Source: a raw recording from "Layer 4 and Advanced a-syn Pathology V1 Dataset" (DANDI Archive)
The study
The authors injected alpha-synuclein preformed fibrils, which seed Lewy-like aggregates, into mouse primary visual cortex (V1) and imaged neuronal calcium in vivo: Scnn1a-Cre:GCaMP8s mice at 3-6 months after injection, and Thy1-jRGECO1a mice at an advanced stage. The files do not say whether this mouse received fibrils or was a control.

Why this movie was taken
It is one of many runs collected to follow V1 activity; nobody chose it for what it shows. It is a two-photon recording of a live mouse 5 months after injection, in a run labelled DG (read as drifting gratings; stimulus times not stored). GCaMP8s, targeted mainly to layer 4 excitatory neurons, brightens when they fire; it does not label aggregates. Left: fluorescence, fixed contrast, gamma 0.8. Right: same field, dF/F above each pixel's 30th percentile in this clip, 0% black to +122% white; decreases are not shown, fine speckle is noise and embossed edges are tissue motion. Imaging was at 10 Hz, four raw frames averaged per movie frame (0.4 s), so fast events are blurred; 59.6 s excerpt (raw frames 52-651 of 1500), rigidly aligned, smoothed; bleaching not corrected. Scale not recorded; orientation may be rotated or mirrored.

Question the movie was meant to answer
Which labelled cells change in calcium signal during a visual stimulation run, when, and are changes shared across the field?

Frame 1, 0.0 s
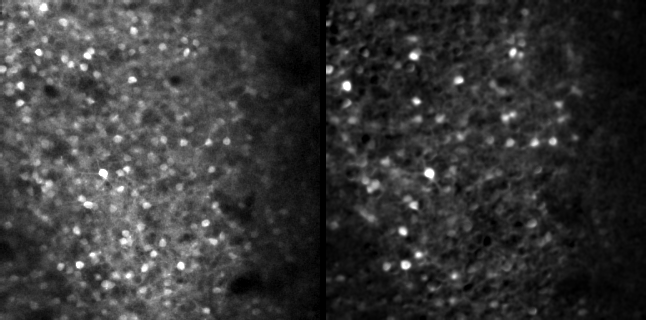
These are layer 4 excitatory neurons of mouse primary visual cortex, small cells packed among the processes of their neighbours. In V1 generally, they receive visual input from the thalamus, excite one another, are held in check by inhibitory cells that should be mostly unlabelled here, and pass activity largely to layer 2/3. Spikes open voltage-gated calcium channels, and calcium binding brightens GCaMP8s, so a bright soma reports recent firing. Drifting gratings typically drive different subsets according to orientation and direction, so the run can show whether cells act separately or together. It cannot show aggregates, and this animal's fibril status is unknown.

At the start, activity is sparse: a few hundred labelled somata can be made out, but only about 30 stand well above their own baseline in dF/F. The strongest neuron also lights up thin processes leaving its soma, probably dendrites, suggesting a strong calcium rise throughout the cell. Active cells sit beside quiet ones. The neuropil between them is raised by about a fifth over its clip baseline, so some shared activity is present, but this is not a burst of all the somata. Whether a grating is on is unknown. Dark gaps among the cells are probably blood vessels; the dim flank may reflect vessel shadowing, weak expression or poor optical access, so its low signal does not establish silence.

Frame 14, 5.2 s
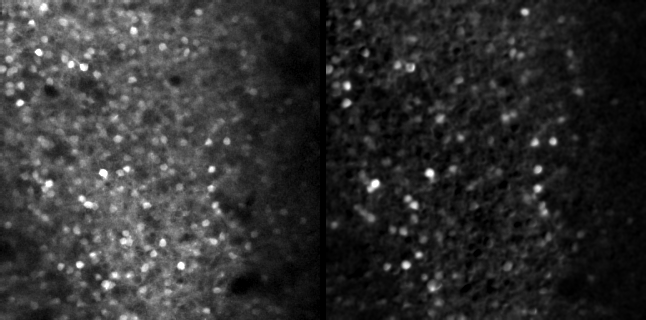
A large set of layer 4 neurons stays active together while part of its membership changes. About 30 to 40 cells stand well above the neuropil throughout, and roughly 60% of those active at the start are still active near 5 s. Others, mostly in the upper half of the field, fade within about 2 s. A neuron on the opposite flank from the dim zone becomes strong by 3.6 s, and a small group bordering the vessel-like gap brightens nearly together at 4.4 s. A pair in the upper field follows by 5.2 s. This partial turnover would fit a changing stimulus recruiting cells with different preferences, but spontaneous activity or shifts in arousal could also produce it.

The strongest neuron stays bright throughout, though weaker at 5.2 s, when its processes have also faded. GCaMP8s usually decays well within a few seconds, so it probably kept firing. The neuropil brightens across the whole field twice, most strongly at 2.0 s, when no comparable set of somata joins, and again at 4.4 s with the group by the gap, falling back within 0.4 s each time. Brief shared axonal and dendritic activity is probable; tissue shifts of less than half a pixel are too small to brighten the whole field, though a focus or brightness change is not excluded.

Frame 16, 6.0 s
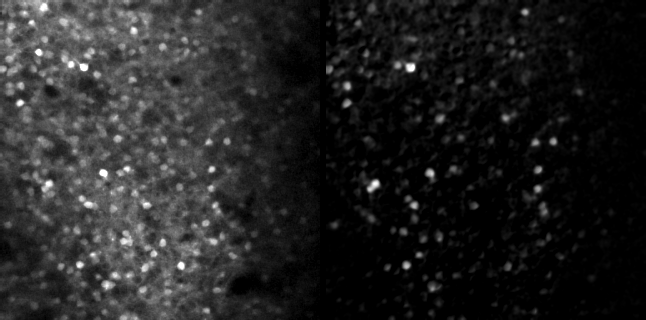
Shared background activity drops away while individual layer 4 neurons stay active. Between 5.6 and 6.0 s the neuropil falls to its clip baseline through the middle and lower field, with a weaker residue in the upper field. This is probably a pause in the summed calcium of many fine dendrites and axons, as when common drive eases or a stimulus ends. The tissue sits slightly displaced, which embosses cell edges, but it holds the same position across this step, so lateral movement does not explain the fall; a focus or overall brightness change could.

The vessel-bordering group and most other active somata keep their excess over the surrounding neuropil, consistent with continued firing or with calcium and GCaMP8s still decaying; much of their dimming is the loss of the shared signal. In the upper-field pair, one neuron brightens sharply by 6.0 s while its neighbour does not. That cell has probably fired a fresh burst, showing that recruitment remains cell-specific even as the shared signal falls.

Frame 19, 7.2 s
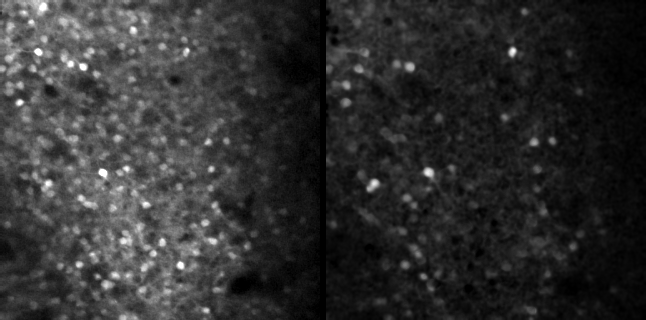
Much of the early active set shuts down within one step, and shared neuropil signal then returns without it. Between 6.0 and 6.4 s the number of strongly active somata falls from about 29 to 13, and they do not recover as the background does, so this is probably a real drop in firing with calcium clearing. The vessel-bordering group and the upper-pair cell that surged at 6.0 s are among those that fade.

The background stays low at 6.4 s, rises by 6.8 s and strengthens again by 7.2 s, probably from calcium in many dendrites and axons. The tissue jumps by less than a pixel at 6.4 s and settles by 6.8 s, which explains the changing embossed edges but not a field-wide rise; a focus or brightness change remains possible.

At 7.2 s an upper-field neuron near the dim flank, active at the start but almost quiet at 6.4 s, brightens abruptly, probably after a burst. Two cells at the opposite edge also rise, and one lights a thin process; so does an already active mid-field neuron, probably as calcium enters its dendrite. Drive may be returning to a different subset, but stimulus and arousal remain indistinguishable.

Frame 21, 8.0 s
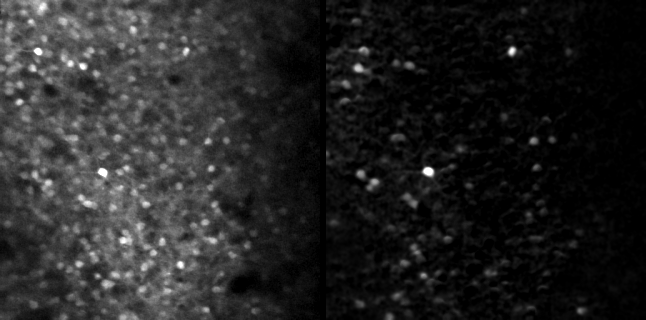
A few layer 4 neurons increase their firing while the shared neuropil signal falls again. The mid-field neuron surges by 7.6 s, with several thin processes visible around its soma, and its soma stays bright at 8.0 s as they fade. It has probably fired a strong burst that carried calcium into its dendrites. Thin dendrites generally clear calcium faster than a soma, although a small focal shift could also hide them.

Its neighbours behave differently: beside a bright adjoining pair that dims, a third cell brightens by 8.0 s. One cell near the edge opposite the dim flank also strengthens, while the upper-field pair continues to fade. The neuron near the dim flank that fired at 7.2 s remains bright, so it has probably kept firing.

Neuropil is near baseline by 8.0 s, about a tenth below its level at 7.2 s. Embossed edges returned at 7.6 s, but the tissue moves by less than a pixel, too little to dim the whole field, so easing common drive is plausible; a focus or brightness change is the remaining alternative.

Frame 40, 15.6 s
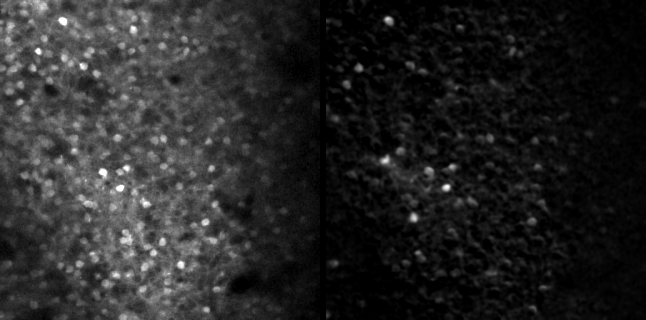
Layer 4 activity narrows to a few strongly active neurons, then passes to new ones, with no sustained field-wide response. By 9.2 s, a cell close to the surging mid-field neuron brightens strongly, as does an upper-field cell with a thin process alight, probably a dendrite filling with calcium. The upper-field cell fades by 12.0 s as its neighbour strengthens. The mid-field neuron falls early, yet the cell beside it stays high through 15.6 s, too long for one brief burst, so it probably kept firing. The neuron near the dim flank fades gradually.

Neuropil rises at 9.2 s, falls below baseline nearly everywhere by 10.0-10.8 s, leaving only a few somata, partly recovers from 11.2 to 13.2 s and falls again near 14.0 s. The tissue moves less than a pixel, far too little to dim the field by about a fifth, so withdrawal of common drive is plausible, but a focus or overall brightness change could do the same.

At 15.2-15.6 s another upper-field neuron activates, and a compact source left of the mid-field pair brightens amid local haze, possibly dendrites or an out-of-focus cell. Weaker cells with one-sided edges remain uncertain.

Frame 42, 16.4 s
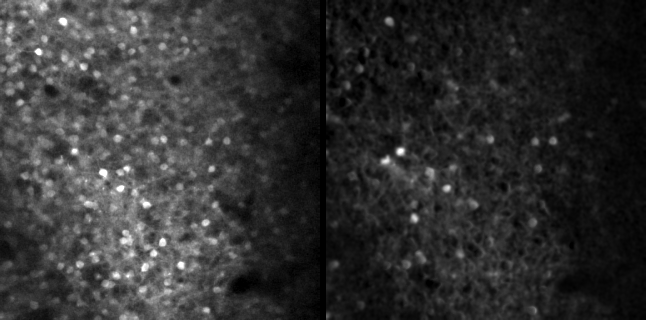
Shared activity rises through the layer 4 neuropil while a few more neurons join. From 15.6 to 16.4 s the background strengthens stepwise, most in the middle and lower field, and by 16.4 s a mesh of fine processes brightens around many cell bodies that stay dark. Embossed edges fade over the same steps, but this sub-pixel settling is too small to brighten the field. The mesh is probably calcium in dendrites and axons, including those of cells outside this plane, so common drive can rise without most local somata firing strongly; a focus or brightness change is not excluded.

Beside the hazy compact source, a weakly active neuron climbs at 16.0 s and surges by 16.4 s, probably with sustained or repeated firing. The source and its haze persist as the tissue steadies, so they are unlikely to be a motion artefact. Two neighbouring somata toward the dim flank also rise together, consistent with shared input, while the recently active upper-field neuron and the long-active mid-field cell dim. Stimulus and arousal remain indistinguishable.

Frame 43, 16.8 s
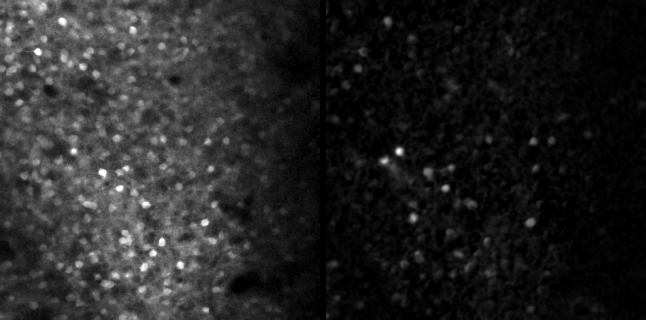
The shared neuropil signal collapses within 0.4 s while the strongest layer 4 neurons keep most of theirs. The mesh of fine processes that brightened by 16.4 s falls to or near baseline across the middle and lower field. Fine dendrites and axons can clear calcium quickly, so common input may have eased. Somata shift slightly, and several in the lower field gain one-sided edges, but the shift is about half a pixel and cannot dim the whole field; a focus or brightness change could.

The neuron that surged at 16.4 s brightens a little further against this fall, so it is probably still firing, and the compact source beside it stays bright, through continued firing or calcium not yet cleared, while the haze around the source shrinks. Most other active somata dim modestly. One cell near the vessel-like gap by the dim flank also brightens slightly, perhaps with fresh firing, though its slight displacement makes this tentative. Weaker lower-field somata that seem to appear now may be motion edges rather than newly recruited cells.

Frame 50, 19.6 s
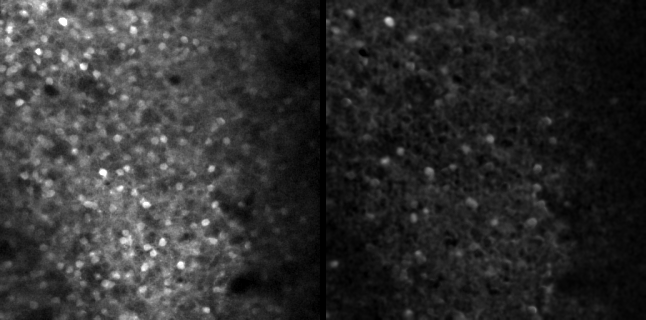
The layer 4 neurons that led the last burst wind down separately, and then the shared neuropil signal rises without matching recruitment of somata. The neuron that surged at 16.4 s falls by about 40% by 17.6 s and has lost most of its signal by 18.4 s, as expected when strong firing stops and calcium and GCaMP8s decay. Its compact neighbour fades more slowly, so it may have kept firing weakly. The cell beside the vessel-like gap also declines while staying round and in place, which supports real calcium there at 16.8 s. A few neighbours become weakly visible by 18.4 s and persist, but none surges.

Neuropil is low at 17.2-17.6 s, rises at 18.0-18.4 s, is low again at 18.8-19.2 s, then rises broadly at 19.6 s, leaving many somata as dark spots. Shared input to dendrites and axons could do this, but a focal shift is a strong alternative: one bright upper-field soma falls below baseline and vessel borders gain edges. Another upper-field neuron brightens, probably with renewed firing.

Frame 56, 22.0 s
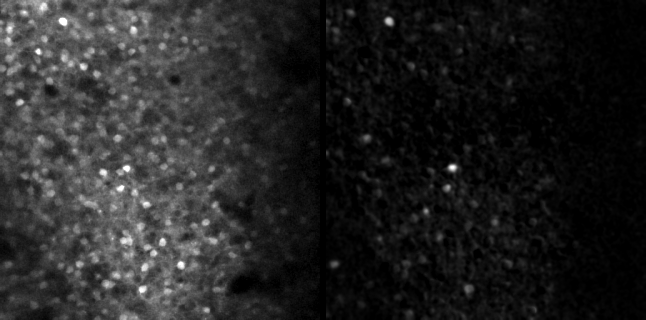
Layer 4 activity narrows again as shared neuropil signal falls and a new neuron fires strongly. A weakly active mid-field cell climbs from 20.8 s, is strong by 21.6 s and remains so at 22.0 s. A rise spread over about a second, slower than GCaMP8s usually responds, suggests repeated spikes rather than one brief burst. The mid-field cell that fired from about 9 to 17 s becomes clear again by 21.6 s and stays moderately bright, perhaps through shared input. Another mid-field cell that was already active fades, so even neighbours do not follow one time course. A lower-field neuron peaks at 21.6 s and weakens by 22.0 s, while the strong upper-field neuron stays bright throughout, probably through continued firing.

Neuropil stays raised through 20.8 s, drops at 21.2 s, partly rebounds at 21.6 s and falls near baseline by 22.0 s. Easing common drive is plausible. Vessel-border edges accompany the high phase and fade later; lateral movement is too small to set these swings, but a focal change could contribute. The strongest somatic rise persists through them, which supports real firing.

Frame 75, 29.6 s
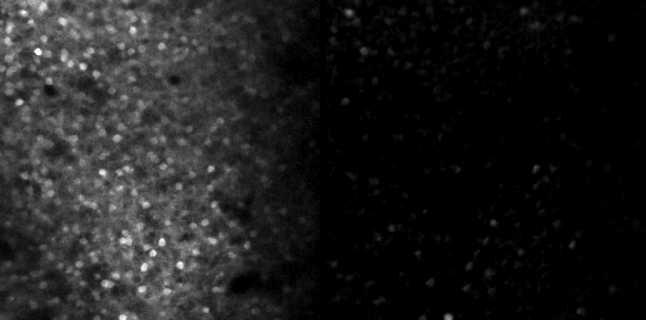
Layer 4 recruits a wider set of neurons, then falls nearly quiet, and a second rise in shared signal brings few somata with it. By 23.2 s the neuropil brightens as two adjoining lower-field cells and several near the edge opposite the dim flank become active, consistent with common input pushing some cells past threshold. The strong mid-field and upper-field neurons stay bright through 24.4 s, weaken by 25.6 s and are faint by 27.2 s, so their firing has probably eased and calcium is clearing. Neuropil is below baseline nearly everywhere at 26.0-27.2 s.

From 27.6 s diffuse signal returns, and by 28.0 s it covers most of the field. The earlier leaders do not return, but one lower-field neuron surges again at 27.6 s and is still weakly raised at 29.6 s, a cell at the lower image border becomes strong, and an upper-field cell shows a thin process, probably a dendrite. By 29.6 s the neuropil is again below baseline. These field-wide swings are far larger than sub-pixel displacement could cause, so changing common drive is plausible, though a focus or overall brightness change could contribute.

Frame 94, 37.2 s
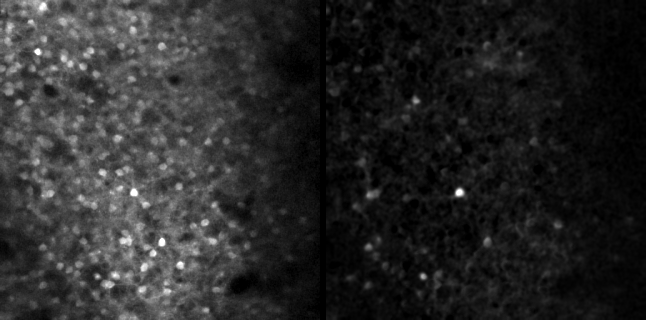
Layer 4 activity contracts to about two strong neurons, then shared signal returns with a different set of cells. A cell at the upper image border brightens sharply at 31.2 s and then declines slowly. An upper-field neuron near the edge opposite the dim flank surges by 32.0 s, stays strong at 33.6 s and is fading at 34.8 s, so it probably fired repeatedly before stopping. Its signal persists through displacement that gives much of the field embossed edges, which supports real firing; the weaker cells appearing then are uncertain.

At 34.8 s the neuropil is below baseline nearly everywhere. A mid-field neuron becomes strong at 35.2 s, as the neuropil starts to recover, and stays so through 37.2 s, probably through continued firing. A lower-field cell peaks at 36.4 s and then dims, an upper-field one eases slightly, and a source near the edge opposite the dim flank strengthens.

The neuropil mesh around dark somata at 37.2 s carries little embossing and is patchy, strongest toward the dim flank, which favours shared dendritic and axonal calcium over motion or a uniform brightness change, but a focus change remains possible.

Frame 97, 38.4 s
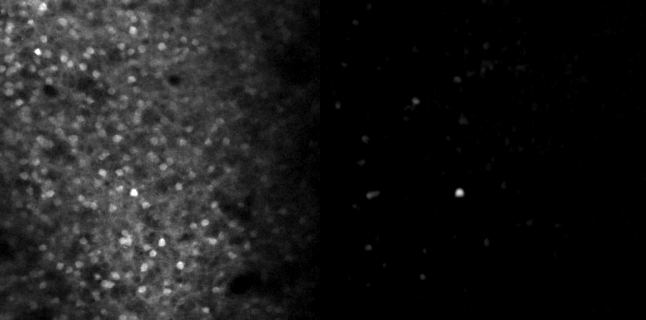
The shared neuropil signal collapses while one layer 4 neuron stays strongly active. The mesh of processes holds through 37.6 s, falls first in the middle and lower field by 38.0 s, and is below baseline nearly everywhere by 38.4 s, 3.6 s after the last such low. Fine dendrites and axons can clear calcium this fast if common drive eases. The tissue hardly moves during this fall, and the order across the field argues against a single uniform change in brightness. Several upper-field somata, and one near the edge opposite the dim flank, become clearer as the mesh fades; loss of surrounding background would do this, though a small focal shift could too.

The mid-field neuron stays bright through 38.0 s and dims only modestly by 38.4 s. Active since 35.2 s, it has probably fired repeatedly. An upper-field neuron and the source near the edge opposite the dim flank fade, consistent with less firing and calcium clearing, though loss of background light may contribute. No new neuron surges, so the field ends nearly quiet.

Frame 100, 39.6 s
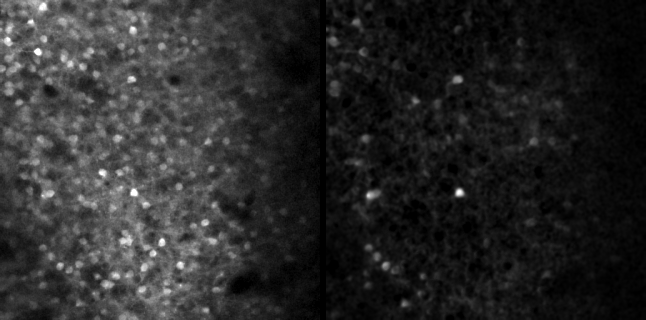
Layer 4 comes out of its near-quiet moment as a small set of neurons activates and shared neuropil signal returns. Near the edge opposite the dim flank, an elongated source, possibly two touching somata, strengthens from 38.8 s and is bright by 39.2 s, probably through renewed firing. Below it, a short row of neighbouring somata rises almost together: two are faint at 38.8 s, the row is clear by 39.2 s, and its lowest members strengthen further by 39.6 s as the upper ones level off. This fits common input with cell-specific spiking. An upper-field neuron brightens at 39.6 s, while the mid-field neuron stays strong, so it has probably kept firing since 35.2 s.

Neuropil recovers over about 0.8 s into a mesh around dark somata, rising last in the upper field. Few embossed edges appear, so shared dendritic and axonal calcium is plausible, though a focus change could also restore it.

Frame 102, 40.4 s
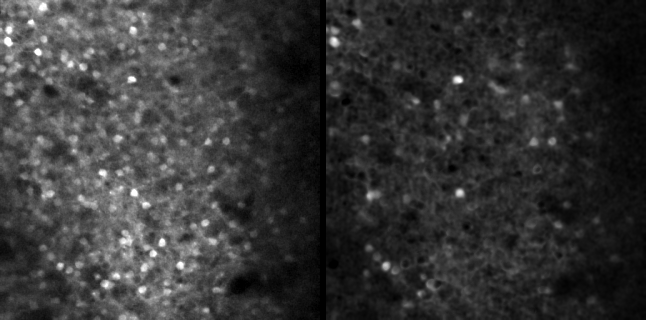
Shared activity builds further in the layer 4 neuropil while the active set of somata shifts toward the dim flank. The background rises slightly by 40.0 s and broadly by 40.4 s, by some 12-26% across the field and most toward the dim flank, probably from calcium in many dendrites and axons. Rings and crescents appear around some lower-field somata and one near the dim flank; GCaMP is kept out of the nucleus [PMC10060165], so rings can be raised cytoplasm or neuropil around a dark nucleus, although a small focal shift could also bring them out. The tissue barely moves laterally.

The upper-field neuron that had begun to brighten surges by 40.0 s and holds, probably with a fresh burst. Of two neighbouring somata toward the dim flank, one is already active and the other joins by 40.0 s, consistent with shared input. A neuron at the opposite edge surges at 40.4 s.

The elongated source there fades, and the lowest cell of the row peaks at 40.0 s then dims while its bright neighbour persists. The mid-field neuron weakens only slightly, so it probably still fires.

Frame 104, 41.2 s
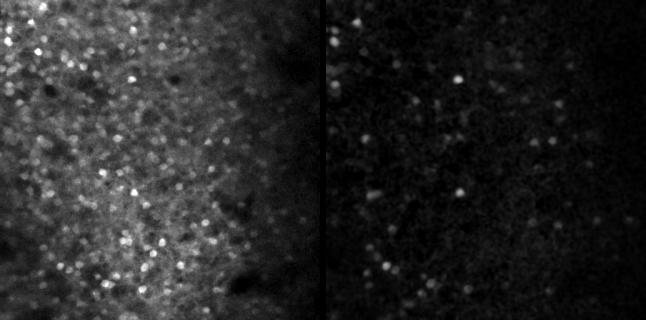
The shared neuropil signal collapses again while layer 4 keeps a scattered set of active somata. The mesh of processes eases slightly by 40.8 s, then falls to near baseline across the field by 41.2 s. Common drive may have eased, with fine dendrites and axons clearing calcium quickly. Lower-field somata that were rings at 40.4 s become filled discs as the mesh disappears; the tissue stays in place laterally, so either the loss of calcium around them or a small focal change could do this.

Against that drop, a few cells brighten. A lower-field neuron above the short row appears by 40.8 s and holds, and several somata near the edge opposite the dim flank strengthen relative to their surroundings by 41.2 s. These have probably fired, though a change of focus could also reveal them. The strong upper-field and mid-field neurons dim only modestly, consistent with continued firing or calcium not yet cleared. The elongated source keeps fading.

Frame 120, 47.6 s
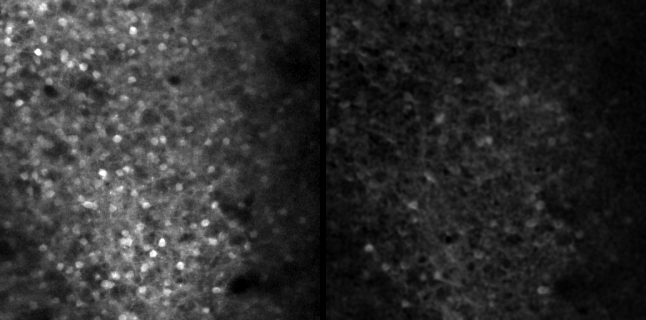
Layer 4's leading neurons wind down separately, and shared neuropil signal then returns without strong somatic firing. The mid-field neuron active since 35.2 s fades by 43.2 s and is nearly lost by 44.4 s, so its repeated firing has probably stopped. Beside it, an elongated source appears at 43.2 s, holds from 43.6 to 44.8 s and is nearly gone by 46.4 s, consistent with a separate bout of spikes. It lies where the strongest neuron of the opening seconds was and extends along that cell's process, so it may be the same neuron and its proximal dendrite. The strong upper-field neuron fades over about 5 s, slower than GCaMP8s decay alone, so it probably kept firing weakly.

Neuropil falls below baseline at 42.4 s, recovers by 43.2-44.0 s, then almost the whole field, somata included, falls by 46.4-46.8 s. With the lows at 34.8 and 38.4 s, this makes a shared dip about every 4 s, a regularity that would fit a repeated stimulus, though stimulus times are unknown. Cells of the short row that seem to vanish at 42.4 s stay above their surroundings, so the dip is shared rather than their silence. At 47.6 s fine processes stand out around dark somata, probably carrying dendritic and axonal calcium.

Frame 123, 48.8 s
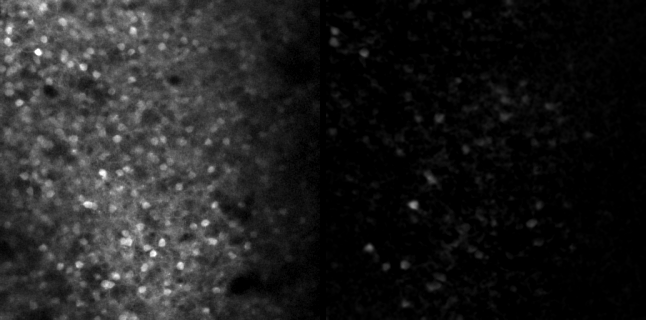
The shared neuropil signal drains away over about 1.2 s, while one layer 4 neuron keeps brightening against the fall. The fine mesh persists at 48.0 s amid one-sided edges from tissue displacement, weakens by 48.4 s and is below baseline nearly everywhere by 48.8 s, leaving a faint patch of processes in the lower field. The last step brings little embossing, so easing common drive with calcium clearing from fine processes is plausible, but a focus or overall brightness change still fits.

The strengthening neuron, a mid-field cell with a tapered soma, climbs at each step, so it has probably kept firing. A lower-field neuron rises by 48.0 s, peaks near 48.4 s and then dims, more like a shorter bout of spikes. Two upper-field somata near the edge opposite the dim flank also become clear by 48.4 s, though settling tissue may help reveal them. A lower-field cell near the dim flank is lost by 48.0 s, too entangled with displacement to call silencing.

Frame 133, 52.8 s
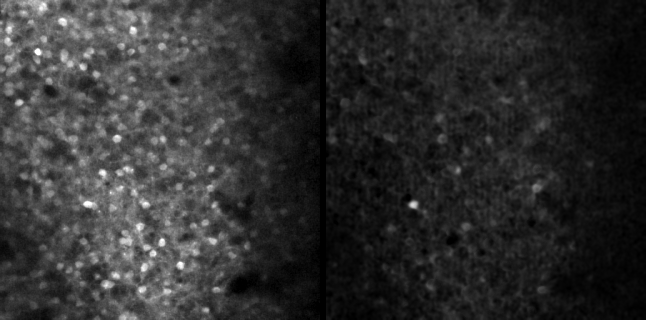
One layer 4 neuron stops and restarts while most of its neighbours stay weakly active. The tapered mid-field neuron dims by 49.6 s, is weakest near 50.8 s, begins to recover at 51.2 s and is strong again from 51.6 s through 52.8 s. This probably reflects two bouts of spikes, with calcium falling between them, although displacement at 50.8 s makes the low point less certain. The bright lower-field neuron instead fades and is lost by 51.6 s, consistent with its firing ending.

Neuropil recovers slightly by 50.0 s and falls below baseline by 50.4 s, before embossing spreads at 50.8 s, so displacement did not cause that fall. The weak return starts in the lower and middle field at 51.2 s, lies mainly in the upper field away from the dim flank at 51.6-52.0 s, and gives way to another low at 52.4 s. At 52.8 s a veil covers the whole field, graded from about 5% in the lower field opposite the dim flank to 15% or more toward it. That unevenness suits shared neuropil calcium better than a uniform brightness change, although fine striping and a few somata sinking below baseline leave a focus change possible. A cell by the vessel-like gap near the dim flank becomes clear then, through fresh firing or by coming into focus.

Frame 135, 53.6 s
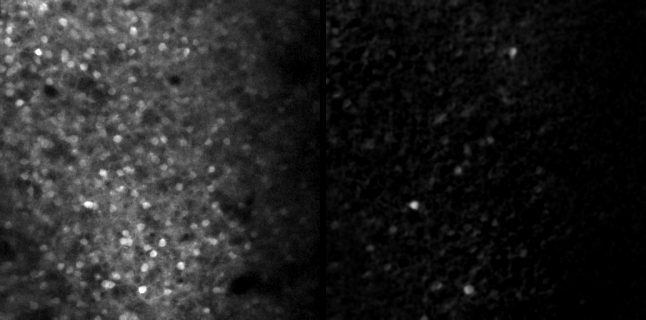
Layer 4 re-engages two neurons as the shared neuropil signal falls away. A lower-field neuron appears by 53.2 s and holds at 53.6 s, when an upper-field neuron toward the dim flank brightens abruptly. Both have probably fired fresh bursts, since they stand out as discrete somata against a falling background. The upper one is the cell that flared at 7.2 s, and the lower one sits where a neuron flashed at 21.6 s, so these are probably cells rejoining rather than new recruits. The tapered mid-field neuron stays strong throughout, so its second bout probably continues, while a weaker mid-field neighbour dims only modestly.

Neuropil weakens only slightly by 53.2 s, then drops close to baseline almost everywhere by 53.6 s. The dark edge beside the tapered neuron moves from above it to below it in that same step and fine embossing spreads, but this displacement is a small fraction of a pixel, so easing common drive or a focus or brightness change is more likely behind the drop.

The cell by the vessel-like gap already fades at 53.2 s, while the background is still raised, consistent with a brief spike burst or slipping out of focus.

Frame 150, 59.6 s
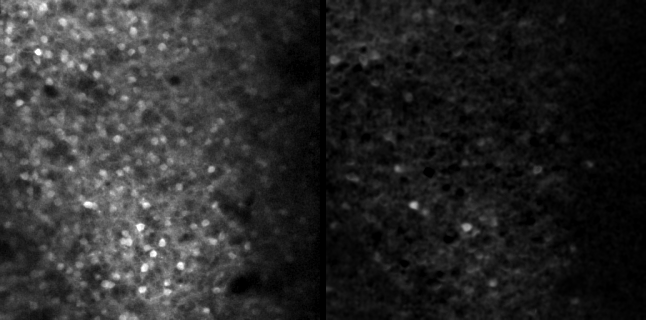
One layer 4 neuron keeps firing while shared signal falls and returns twice and a few other cells come and go. The tapered mid-field neuron stays visible throughout, so its second bout has probably continued since 51.6 s. Its dips near 54.4 and 58.0 s coincide with falls across nearly the whole field, and so need not mean it paused. The upper-field neuron that flashed at 53.6 s is almost gone by 54.4 s, consistent with a brief burst, while the lower-field one fades over several seconds. A neuron just above the tapered cell appears by 56.0 s, peaks at 56.4 s, weakens, and is rising again at 59.6 s. Another in the lower field is faint from 55.6 s and strong by 59.6 s, probably through renewed firing.

Neuropil recovers first in the lower field at 55.2-55.6 s, covers most of the field at 56.0-56.4 s, is falling by 56.8 s, is low near 58.0 s, and returns broadly by 59.6 s, when many somata stay dark. Lows near 54.8 and 58.0 s continue the spacing of about 4 s seen since 34.8 s, so shared input paced by a repeated stimulus is plausible, but focus or brightness changes remain possible. The clip ends with no sustained response shared by most somata.

